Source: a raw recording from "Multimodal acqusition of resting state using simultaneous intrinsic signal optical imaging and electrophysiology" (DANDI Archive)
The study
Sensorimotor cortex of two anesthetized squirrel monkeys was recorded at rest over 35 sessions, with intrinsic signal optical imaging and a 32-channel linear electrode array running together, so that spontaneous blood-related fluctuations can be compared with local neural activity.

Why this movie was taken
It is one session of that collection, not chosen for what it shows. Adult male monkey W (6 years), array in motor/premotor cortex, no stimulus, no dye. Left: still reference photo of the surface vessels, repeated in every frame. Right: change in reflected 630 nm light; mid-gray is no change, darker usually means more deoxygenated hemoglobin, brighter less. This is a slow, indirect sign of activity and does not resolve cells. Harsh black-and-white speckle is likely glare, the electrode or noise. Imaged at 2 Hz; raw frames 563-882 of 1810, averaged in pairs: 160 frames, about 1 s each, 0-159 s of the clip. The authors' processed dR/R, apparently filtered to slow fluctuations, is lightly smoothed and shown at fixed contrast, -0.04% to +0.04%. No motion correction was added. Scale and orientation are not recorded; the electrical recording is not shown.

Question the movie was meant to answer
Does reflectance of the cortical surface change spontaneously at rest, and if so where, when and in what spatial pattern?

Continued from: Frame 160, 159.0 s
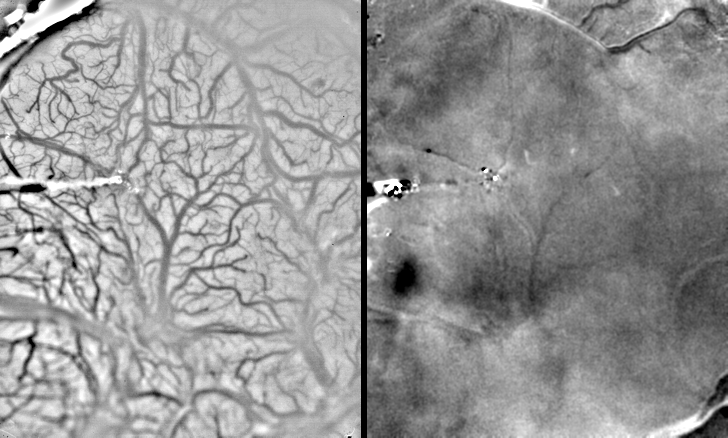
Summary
In motor and premotor cortex, arterioles set the inflow to capillary beds, neurons and glia consume oxygen, and surface veins collect the outflow. Tissue darkens at 630 nm when deoxyhemoglobin or blood volume rises. Over 159 s without a stimulus, this balance kept shifting in separate territories, usually over several seconds. Cortex on either side of the broad vessel, chiefly near its junction with the trunk, swapped phase at about 26–31, 70–75 and 132–135 s, in step with small shifts of the whole vessel pattern. A compact centre beyond the trunk base darkened by 94–96 s and again by 109 s.

The branching trunk, probably a vein, darkened at 20–24, 38–43, 82–88, 100–108 and 157–159 s. Dark neighbouring tissue came first in some of these, notably 82–88 s, but that tissue was bright before 20–24 s, a strip beside the trunk darkened with it at 40 s, and near 62 s the trunk did not follow at all. No fixed tissue-to-trunk delay emerges over the clip. Its near-tip segment and side branches sometimes changed separately, probably because they drain different tissue. Vasomotion, local neural activity or both could drive these swings. Slight brain movement probably contributed, along vessel edges and to the swaps.

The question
This movie answers partly. Reflectance clearly changes at rest, in both tissue and vessels and throughout the clip. The pattern is a patchwork: at 31 s dark tissue beside the trunk base lies across the broad vessel from brighter cortex, at 62 s dark territories lie below the electrode and near the far edge, and at 96 s there is a compact dark centre beyond the trunk base. Vessels carry a distinct pattern, with the near-tip trunk bright at 0 s and the trunk dark at 159 s. The field's average stays almost constant, apparently from processing, so any change shared by the whole field is invisible and some opposing signs are built in; in fMRI, removing the global signal can likewise create spurious negative correlations (PMC4923135). Timing is also less secure because nearly all the variation lies below about 0.1 Hz, and such filtering can shape rhythms and rebounds. The cause stays open: the electrical recording is not shown, and oxygenation, blood volume and movement are not separated.

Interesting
1. Neighbouring territories repeatedly swap phase across the broad vessel near the trunk junction. I am fairly sure of the swaps, but not of the cause: small shifts of the vessel pattern, seen alike in distant parts of the field, account statistically for about 45% of the difference. Brain movement may produce them, or blood volume may both move the brain and change its reflectance. The strong darkening at 68–69 s, when the pattern was nearly still, suggests a real blood change there. Unfiltered, motion-corrected data that keep the field average, with arteriolar diameter imaging, would help.

2. Trunk segments and branches change separately: at 159 s one branch is dark with the trunk while the near-tip segment stays faintly bright. Each tributary may report its own drainage territory. I am moderately sure. Imaging flow direction with laser speckle, together with two-wavelength oximetry, could separate oxygenation from venous volume and test whether any tissue-to-vein lag exists.

3. Compact foci darken strongly, below the electrode at 62 and 159 s and beyond the trunk base at 96 s. Each may be the territory of a single penetrating arteriole, or tissue altered by the electrode. I am unsure. Two-photon vessel mapping, comparison with sessions lacking an electrode nearby, and alignment with the simultaneous electrical recording would test this.

